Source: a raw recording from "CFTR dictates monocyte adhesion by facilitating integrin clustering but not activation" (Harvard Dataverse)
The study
The authors ask how the chloride channel CFTR, mutated in cystic fibrosis, bears on monocyte adhesion and on integrins. Flow-chamber runs were made on three days, with or without the chemokine CCL2 and with 0, 10 or 50 uM CFTR inhibitor.

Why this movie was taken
It is one field of many, from 15 September 2022: no CCL2 (inferred from the folder label), 50 uM inhibitor (compound and timing not recorded). Monocyte source is not recorded for this assay; other folders use human blood monocytes. The paper describes a chamber coated with P-selectin and ICAM-1. Single greyscale panel, transmitted light with DIC-like relief; nothing is labelled, so integrins cannot be seen. The dark band at the top appears to be the channel wall. 512 x 512 px, about 0.97 um per pixel (inferred); 200 frames 0.3 s apart, 0 to 59.7 s, every third raw frame, no registration. Flow direction here is not recorded (right to left in most recordings); shear stress and time since flow began are unknown. Cell density varies between fields. 'Rolling' names the assay, not each cell's behaviour.

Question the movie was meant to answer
How do monocytes treated with CFTR inhibitor, without CCL2, behave on the coated surface under flow?

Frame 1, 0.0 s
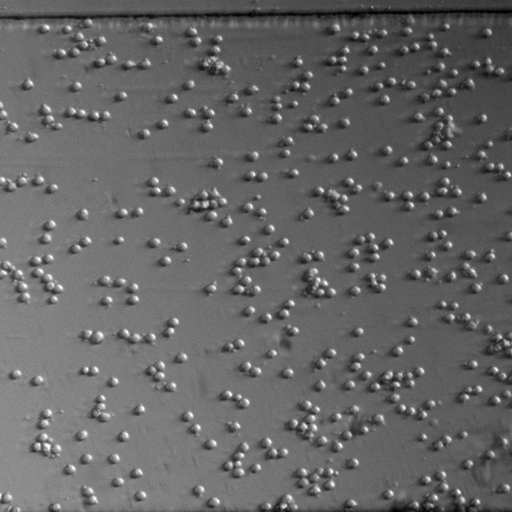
Monocytes, cells that patrol the blood and enter inflamed tissue, are sitting on a floor that stands in for activated endothelium. In such assays, PSGL-1 on the monocyte's microvilli catches P-selectin with bonds that form and break quickly, so a cell under shear tethers and rolls. ICAM-1 is bound by the integrins LFA-1 and Mac-1, which slow and then arrest the cell once they extend and gain affinity. Normally a chemokine such as CCL2 drives that switch through its G-protein-coupled receptor. Here CCL2 is absent (inferred), so the test is whether 50 uM CFTR inhibitor alone alters the balance between rolling, arrest and release.

A few hundred monocytes already occupy the surface, so capture began before filming. Nearly all are round, about 11 um across, with no broad lamellipodia, which fits cells that are rolling or recently arrested rather than spread and crawling. Many sit in short strings and clumps, perhaps because adherent cells snag passing ones through L-selectin and PSGL-1, as in other leukocyte assays, though aggregation before loading would look similar. Small particles on some cells may be platelets or debris. A single frame cannot separate rolling from firm adhesion; displacement over the coming seconds will.

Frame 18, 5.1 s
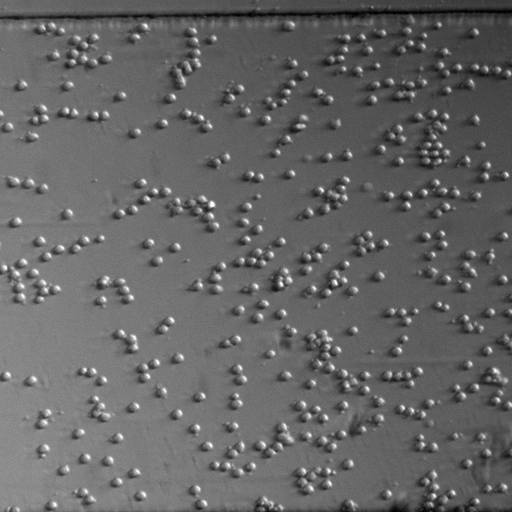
Most monocytes are rolling slowly on selectin-type bonds rather than holding firm. Single cells keep their round shape while drifting the same way along the channel, which gives the flow direction as right to left. Their typical speed is near 1 µm/s, with faster ones at 2-3 µm/s, far slower than the faint streaks that are probably unattached cells in the stream. About a quarter do not leave their place in 5 s, consistent with integrin-supported arrest or strong selectin tethering.

Clumps behave differently. One enters upstream of mid-field between 0.9 and 1.8 s, brakes to a few µm/s within about 2 s, and unpacks into a chain beside cells already there. Another, near the wall, unravels into a string. Upper cells probably feel faster flow and roll over their neighbours until they find the substrate. This supports cell-cell capture in forming strings, although clumps also arrive preformed. Rolling therefore persists under the inhibitor, but its effect on speed or arrest needs the untreated control.

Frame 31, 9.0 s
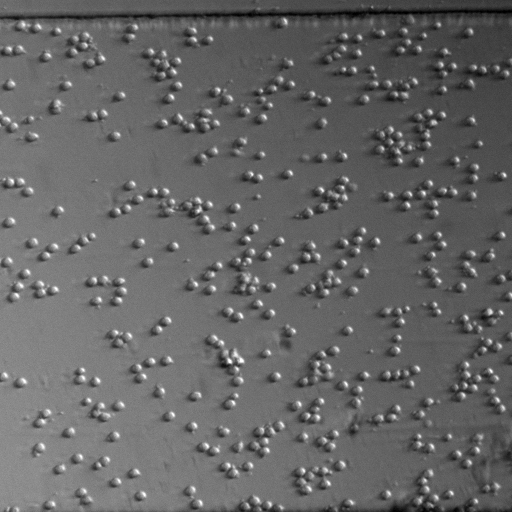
Rolling monocytes are still slow, but clumps advance by repeated release and recapture. The clump near the centre of the field, probably the one that braked earlier, splits: its upper cells stretch downstream by 5.7 s, then peel away and cover about 40 µm between 6.3 and 7.2 s. They slow as they reach cells already on the surface and pack around them by 9.0 s. The rest of the chain stays behind and creeps forward, so the earlier braking was temporary.

The peeled cells were probably stacked where flow is faster, held mostly by cell-cell bonds and few of their own substrate bonds; drag broke these, and downstream monocytes probably recaptured them through PSGL-1 and L-selectin. The long string near the wall also gathers into a compact group.

Many single cells still move about 1-2 µm/s, a few nearer 5 µm/s, and a minority hold still. No cell visibly flattens or spreads, so nothing here suggests widespread conversion to firm, spread adhesion.

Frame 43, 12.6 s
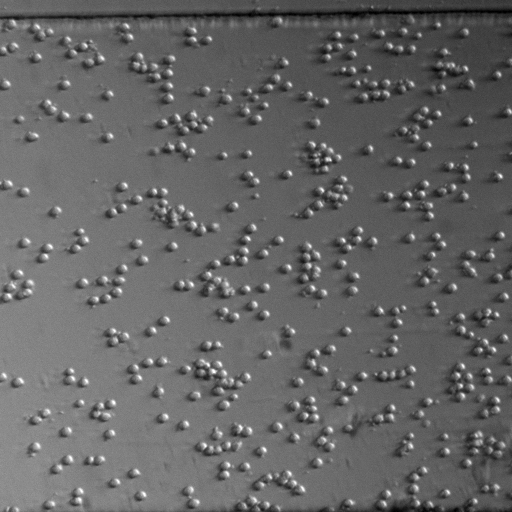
Clumps keep advancing in jumps while their neighbours creep, which supports stacked cells letting go together and being recaptured by monocytes downstream. One clump of roughly ten leaves part of its group behind, covers about 70 µm mostly between 10.2 and 12.0 s (near 40 µm/s), then almost stops by 12.6 s where single monocytes had been sitting. Elsewhere, several cells leave a cluster and appear blurred at 11.4 s, so they are probably above the focal plane, off the surface. They land on a short chain by 12.0 s and unpack beside it by 12.6 s. This braking on contact points to cell-cell capture, probably through PSGL-1 and L-selectin, though P-selectin on the floor could add to it.

Single cells still differ: many creep at 1-3 µm/s, and some scarcely move in 3.6 s. One multi-cell group also holds its place, so clustering alone does not cause release; the number of substrate bonds under each group probably matters. No cell spreads.

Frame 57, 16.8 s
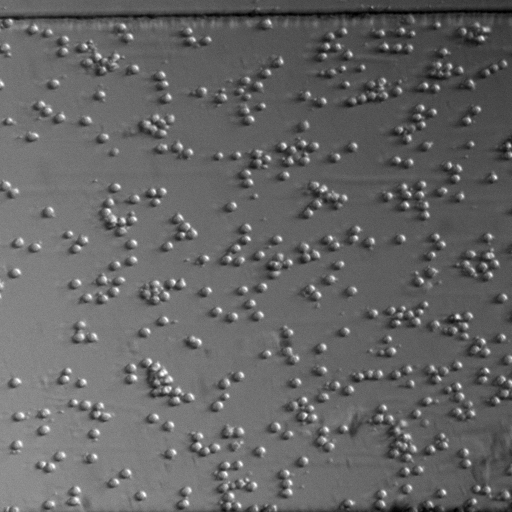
Clumped monocytes advance by turning over as well as by releasing. The cluster in mid-channel that had been dwelling covers about 60 µm, at roughly 20-25 µm/s between 14.1 and 15.3 s, then slows to about 10 µm/s. It meets a slow pair downstream and apparently passes it, since two cells now trail its upstream edge. A second clump barely moves until 15.3 s, then goes at about 25-30 µm/s, leaving several cells behind and reaching a short chain, with no braking yet. A nearby doublet shows a simpler version: its two cells lie side by side, then overlap by 16.2 s, as if the upstream cell is rolling over its partner.

Drag on the raised cell probably levers rear P-selectin bonds apart while cell-cell bonds hold the group together. Downstream monocytes therefore slow clumps without reliably stopping them. The compact clump nearer the wall instead unpacks into a looser group, probably gaining floor contacts.

Many single cells still creep at 1-2 µm/s, a few hardly move, and none spreads.

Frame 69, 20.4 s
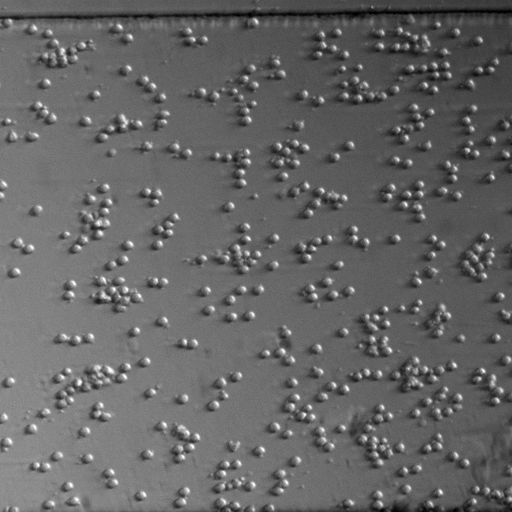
Clumped monocytes now show that they travel by pivoting and stepping over one another. The large clump nearest the downstream end creeps at about 10 µm/s until 18.6 s. Its trailing arm then swings past the slower part, covering about 50 µm in 0.6 s, and by 20.4 s leads a string that reaches cells downstream. Drag probably tore the arm's few floor bonds while cell-cell bonds made a hinge. It leaves cells behind and apparently sweeps up a resting one, so clumps exchange members with the rolling population.

Smaller groups fit this. In a triplet, the third cell appears to move to the front by 17.4 s, and the resulting row barely moves afterward. The overlapped doublet lies side by side again by 18.6 s, supporting rollover. Another clump merges with a loose group downstream and slows, probably sharing the load across more P-selectin contacts.

Single cells still creep or hold, and none spreads.

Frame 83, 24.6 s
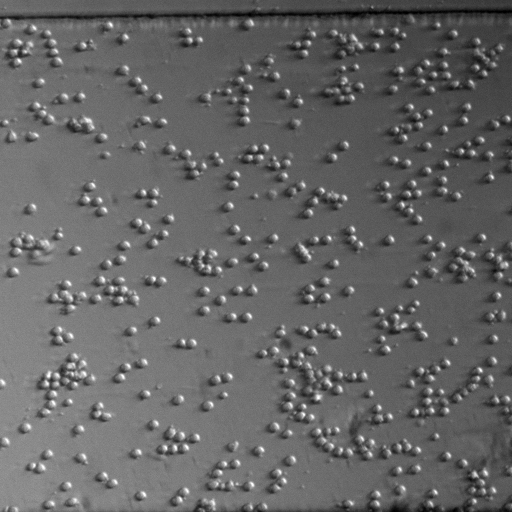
Groups of monocytes released upstream are stalling on groups already resting. In the densest region, a group of about six cells lifts off, leaving a cell behind. It is smeared at 21.9 s, so it is moving fast and probably off the floor, then stops against slow cells downstream by 22.5 s, roughly 60 µm on. A larger clump behind it advances about 20 µm/s overall, shedding cells upstream, and joins the same cells by 24.6 s. Whether that junction holds is not yet clear.

Next to them, a compact clump unpacks into an arc joined to downstream cells, probably gaining P-selectin contacts. Nearer the downstream end, another clump moves about 60 µm and leaves several cells creeping behind, so floor bonds can outlast cell-cell bonds. A row of three, probably the triplet seen earlier, folds into a triangle by 21.9 s, so its pause was temporary.

Most single cells still creep near 1 µm/s or hold, and none spreads.

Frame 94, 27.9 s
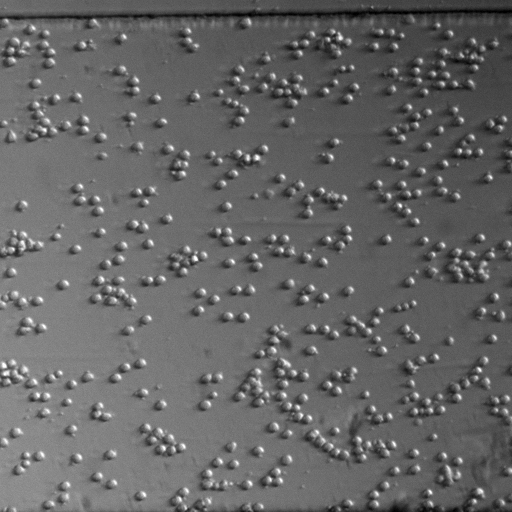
Clumped monocytes can cross a resting group without dragging it along, so the junction left open in the last note does not hold. The big clump in the densest region climbs onto the column of cells downstream and clears it by 25.8 s, at roughly 35-40 µm/s, then slows to 5-10 µm/s and loosens. Most of the column stays put, so its substrate bonds probably outlasted its contacts with the passing clump. Nearer the wall, another clump does stall: it reaches a loose group by about 26.7 s and packs into it, so the outcome varies between encounters.

A pair downstream of the dense region barely moves for 2.7 s, then is gone by 27.9 s. A streak lies just upstream of it at 27.3 s, so a fast cell may have knocked it free. Stillness therefore does not prove durable integrin arrest.

Single cells still creep or hold, and none spreads.

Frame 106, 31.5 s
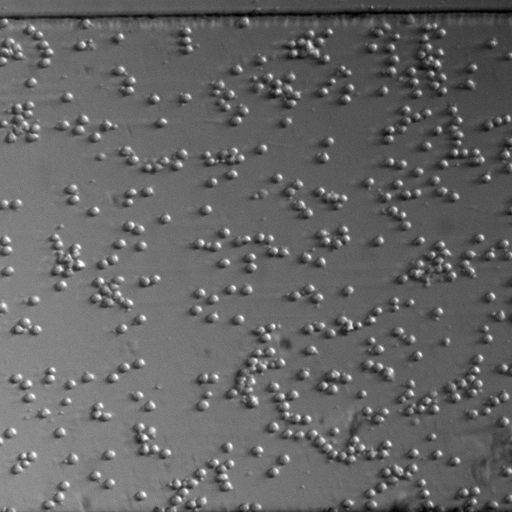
Resting monocytes can let go as a group after a clump has passed, so the hold I credited to the column in the dense region was only temporary for its upper part. About five of its cells are smeared at 29.7 s, and by 30.3 s they have packed against the clump that had climbed past, roughly 20-25 µm downstream. That clump now creeps at only 1-2 µm/s, making it the obstacle. Its cells have probably gained enough P-selectin contacts to bear the load, while the column's were thinned by the encounter.

The same jump-and-brake cycle appears elsewhere. A clump in mid-channel lingers until 29.1 s, covers about 50 µm in 0.6 s, then slows to roughly 15 µm/s as it brushes a resting group and nears single cells beyond it. Near the wall, upstream, another brakes and lengthens into a column across the flow, probably spreading its cells onto the floor.

Single cells still creep or hold, and none spreads.

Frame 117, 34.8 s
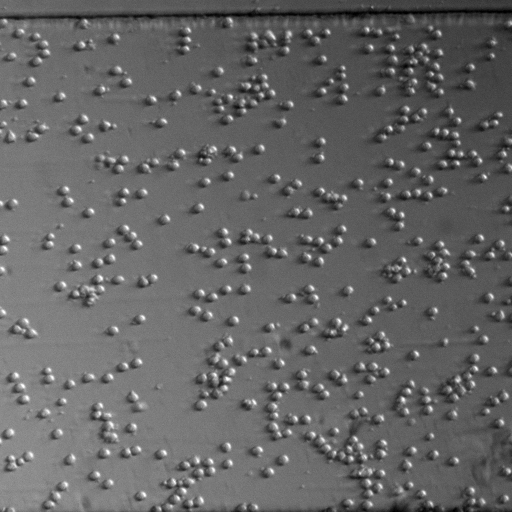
Clumped monocytes keep switching between holding and release, so the large clump I called the obstacle had only a temporary grip. Its upper cells swing downstream onto its front from about 32.1 s. The group then speeds up from roughly 5 to 10-15 µm/s and leaves a short tail of cells behind. The added cells probably raised drag faster than new P-selectin contacts could share it.

Release is sharper toward the downstream end: most of a clump that had barely moved until 32.7 s is smeared at 33.0 s (near 80 µm/s) and gone by 33.6 s, probably carried out of the field. About five cells stay on the floor. In mid-channel upstream, another clump splits, its front advancing about 30 µm while the rear holds, so substrate grip differs within one clump.

Short strings nearby roll up into compact groups, the reverse of unpacking. Single cells still creep at 1-2 µm/s or hold, and none spreads.

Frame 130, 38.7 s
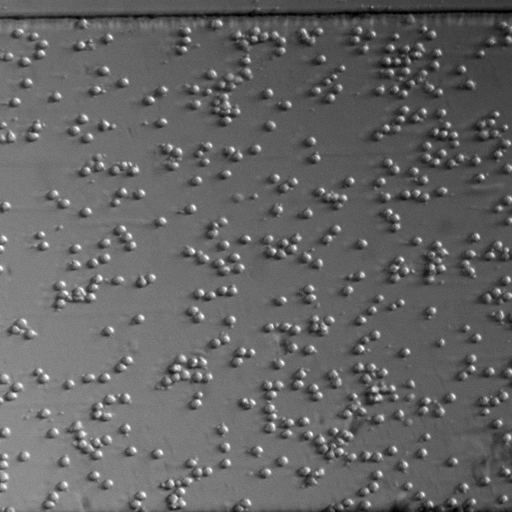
Clumped monocytes are separating by how well each cell grips the floor. A compact group of about seven in the densest region holds until 36.0 s, then has lost roughly half its members by 36.6 s. Cells appear about 80 µm downstream beside a resting monocyte by 37.5 s, probably the released ones recaptured, while about three remain behind. Probably the raised cells, tied mainly to neighbours, broke free, and those with their own P-selectin bonds stayed.

The clump behind them, near the same level, creeps at about 13 µm/s until 37.5 s, then speeds up to roughly 35 µm/s and reaches a short resting row at 38.7 s, with no clear braking yet. The large clump that had been accelerating slows to about 7 µm/s and changes from a column to a broad pack, leaving a pair behind.

By contrast, a curved string of cells advances under 1 µm/s, probably because each member bears on the floor. Many single cells still creep or hold, and none spreads.

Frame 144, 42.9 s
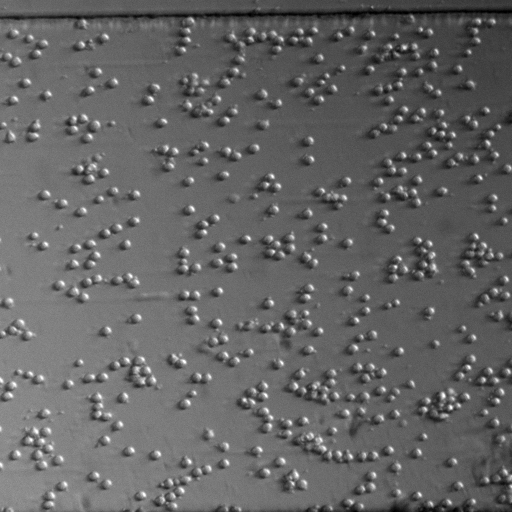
Trailing monocytes are rolling over their neighbours to the front, where they meet the flow with few floor bonds. The clearest case is a row of four: its rear cell rides up by 40.2 s, three cells lie ahead of the fourth by 42.3 s, and the front one is missing at 42.9 s, with a streak just downstream. That is probably the lost cell in flight, though a passing cell could leave the same trace.

Groups show the same exchange. Raised cells from a cluster cross a short resting row from 40.8 s and emerge ahead of it while the row stays. The broad pack sheds about four cells, then brakes from about 13 µm/s to a creep as it joins a resting pair. Near the downstream edge, a clump of about eight pulls apart between 40.2 and 40.5 s: its front half is smeared and leaving the field at 41.1 s, while the rear cells stay on the floor.

A dense new group arrives by 42.3 s, probably from outside the field, and holds among resting cells until 42.9 s, so recapture continues. Single cells still creep or hold, and none spreads.

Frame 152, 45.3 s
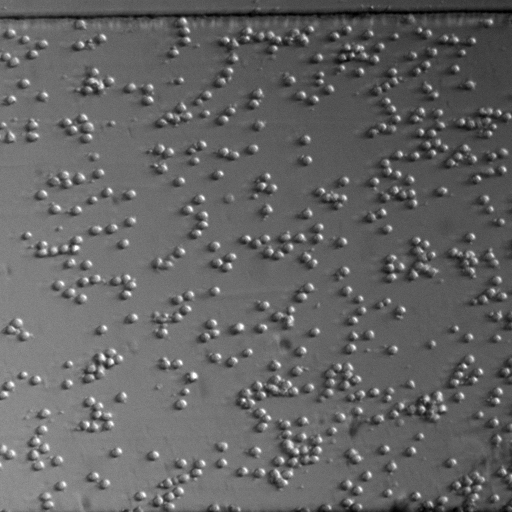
Rolling monocytes speed up together from about 43 s, probably because the flow itself has risen, though no flow change is recorded. Their mean speed goes from about 1.0 to 1.6 µm/s, in every part of the field, and the share that barely moves falls from about a fifth to a tenth. Streaks left by unattached cells lengthen at the same time, as faster flow would make them. The number of cells on the floor does not fall, so most bound cells answer by rolling faster rather than letting go.

Strings and clumps give way in the same seconds. A curved string in the densest region, probably the slow one noted earlier, folds between 43.2 and 43.8 s: its trailing arm sweeps roughly 30-50 µm downstream and packs against the leading cells, which then creep at about 5 µm/s. A group farther downstream holds until 44.7 s, smears at 45.0 s, and is about 35 µm on by 45.3 s. Nearer the wall, a clump averages 40 µm/s, shedding cells, then slows among resting monocytes. Higher drag on cells with few P-selectin bonds would explain these releases, although similar ones came before.

A minority of single cells still hold, and none spreads.

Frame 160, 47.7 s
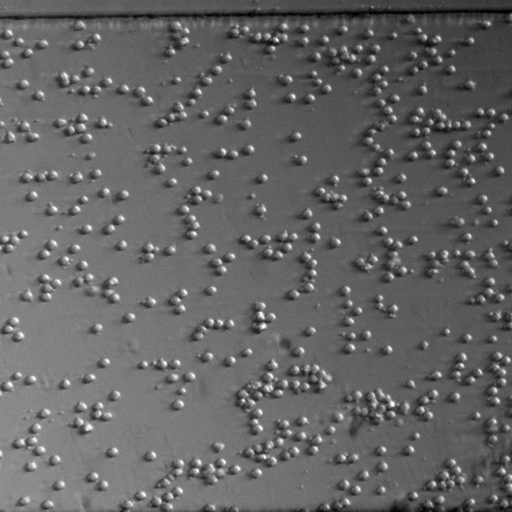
Resting monocytes are acting as brakes for groups that release upstream, and the brake works best where many cells already bear on the floor. In the densest region, a cluster of about eight holds until 46.8 s, smears at 47.4 s, and by 47.7 s is packed against the group about 25 µm downstream, whose leading edge stays put. The larger clump behind runs at about 12 µm/s, surges to roughly 35 µm/s after 46.5 s, then slows and loosens as it takes in a resting row, probably as its cells gain P-selectin contacts.

A neighbouring clump divides: some cells cover about 60 µm between 46.5 and 47.4 s and stop among single cells, while the rest open into a loose string. Toward the downstream end, with few cells ahead, a compact clump creeps until 46.8 s and is gone by 47.4 s, probably out of the field, apparently leaving two cells.

Single cells still creep near 2 µm/s or hold, and none spreads.

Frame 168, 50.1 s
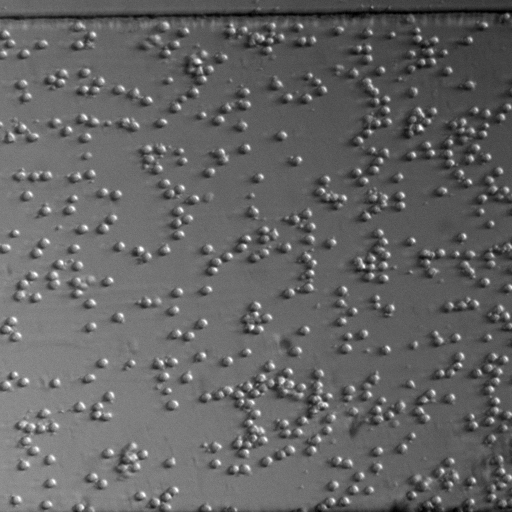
Clumped monocytes still get free flight when their last floor bonds fail, and resting cells still recapture them. Near the wall, a clump creeps until 49.5 s, then covers about 80 µm by 49.8 s (near 270 µm/s). By 50.1 s it overlies a slanting string, moving more slowly, though not clearly stopped. That speed suggests it was mostly off P-selectin and caught through cell-cell bonds; the faster flow probable since about 43 s would also lengthen such a jump.

In the densest region, the large upstream clump rolls at roughly 30 µm/s, sheds a loose group, and brakes against the pack ahead after 49.8 s. The pack's leading edge, which I said stayed put, had only a temporary hold: its cells bunch by 48.6 s, then unreel about 30 µm downstream into a string that barely moves by 50.1 s, probably because each cell regains floor contact.

A short row downstream bunches at 49.2 s, smears at 49.8 s, and apparently loses two cells. Single cells mostly creep near 2 µm/s or hold, and none spreads.

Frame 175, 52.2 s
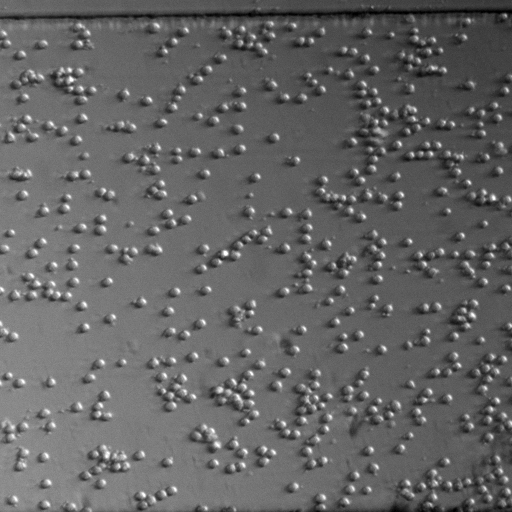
Clumped monocytes keep trading one temporary hold for another. In the densest region, the string I credited with renewed floor contact does not last: from 50.7 s its downstream arm bunches into about five cells, which detach between 51.6 and 51.9 s, cover about 25-30 µm, and pack around a short resting column. The cells behind gather into a compact clump that slows to about 10 µm/s or less. The drop in speed probably comes as more cells gain P-selectin bonds.

Near the wall, the clump that overlay the slanting string edges across at roughly 20 µm/s until 51.6 s, then jumps about 80 µm by 51.9 s, as fast as its previous jump, and brakes among cells downstream. The string stays, so its floor bonds probably outlasted its contacts with the passing clump. Upstream, another clump smears at 51.0 s and then slows as it piles against a resting column.

Single cells mostly creep near 2 µm/s or hold, and none spreads.

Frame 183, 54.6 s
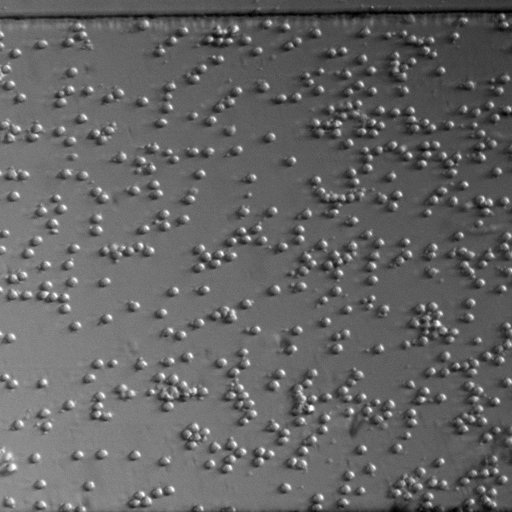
Clumped monocytes still brake best when they meet cells that already bear on the floor. Toward the upstream end, a clump creeps at about 12 µm/s, surges to roughly 35 µm/s after 53.1 s, then nearly stops from 53.7 s as it envelops a resting pair, probably sharing drag across more P-selectin bonds. Farther from the wall, part of the compact clump releases between 52.5 and 53.1 s, covers about 50 µm and packs into a resting group. A column of cells stays behind, so grip again differed within one clump.

The large upstream clump nearer the wall unrolls at 20-30 µm/s into a broad, loose array, slowing to about 10 µm/s by 54.6 s.

The near-wall clump I said had braked was held only briefly: it rolls on at roughly 25 µm/s and leaves the field, dropping several cells. Another downstream clump lurches to the field edge, leaving about two.

Single cells mostly creep or hold, and none spreads.

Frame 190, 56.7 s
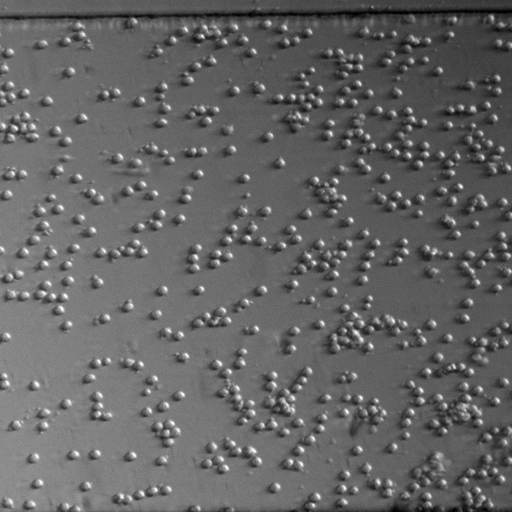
Clumped monocytes still alternate between sharing load and losing grip. The upstream clump that had nearly stopped around a resting pair was held only briefly: it begins to unroll at 54.9 s, stretches into a string by 55.2 s, and its front advances about 60 µm by 55.8 s before almost stopping among resting cells. More cells, some probably from a group farther upstream, pile in behind by 56.4 s, and the enlarged pack barely moves, probably because new P-selectin contacts offset the added drag.

Farther from the wall, a dense newcomer brakes from roughly 80 µm/s to nearly zero between 55.8 and 56.7 s among resting monocytes, while its neighbour pauses and then smears at 56.4 s as it releases again.

Downstream, where fewer cells lie ahead, a clump streaks at 55.2 s and is gone by 55.8 s, probably out of the field, leaving several cells. In the densest region, a curved string folds into a compact group.

Single cells mostly creep at a few µm/s or hold, and none spreads.

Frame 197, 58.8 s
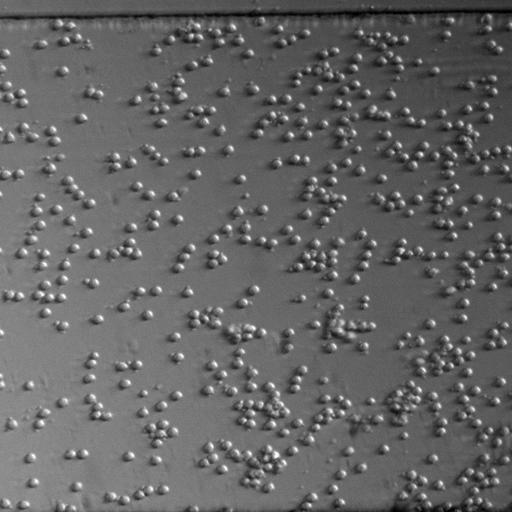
Clumped monocytes are still exchanging one temporary hold for another, including the dense newcomer I said had braked to nearly zero. It lets go after about 57.3 s, rolls roughly 40 µm by 58.8 s and leaves cells behind. The neighbour that released at 56.4 s covers about 170 µm in 2.1 s, smears at 58.5 s, then slows as it reaches a resting group, though it has not clearly stopped.

In the densest region, the enlarged pack unreels into a string by 57.6 s. Its front breaks away, passes a resting pair without taking it along and travels at about 80 µm/s, while the rear folds into a compact group. Drag on the front probably outran its P-selectin bonds and split the clump at cell-cell contacts. Near the downstream edge, another clump smears at 57.0 s and loses its raised members, leaving a few cells.

Single cells mostly creep at a few µm/s or hold, and none spreads.

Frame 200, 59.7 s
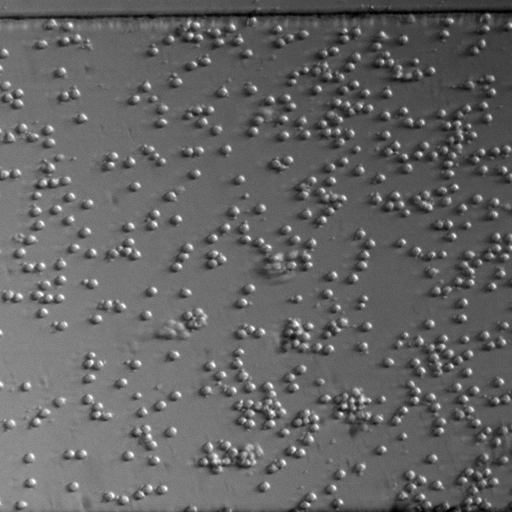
Clumped monocytes are still cycling between release and recapture as the recording ends. In the densest region, the rear group left when the clump split rolls about 40 µm, leaves a few cells behind, and packs onto the resting pair that the front had passed. The same pair therefore failed to stop one group and slowed the next, probably because the outcome depends on how many cells reach P-selectin. The front lets go again after 59.1 s: it leaves three cells and is smeared about 65 µm downstream at 59.7 s, beside a resting group that has folded up.

Nearer the wall, a holding cluster sheds its raised members after 59.1 s, while several cells stay. Farther away, another clump covers about 50 µm and reaches resting cells.

Single cells mostly creep near 2 µm/s or hold, and none spreads. Over the minute, rolling persisted under the inhibitor without CCL2 and quickened near 43 s, and clump holds were usually brief. Yet about one in twenty of the cells present at 0.0 s never left its place, as firm adhesion would give. Whether the drug altered any of this needs untreated cells at matched flow.

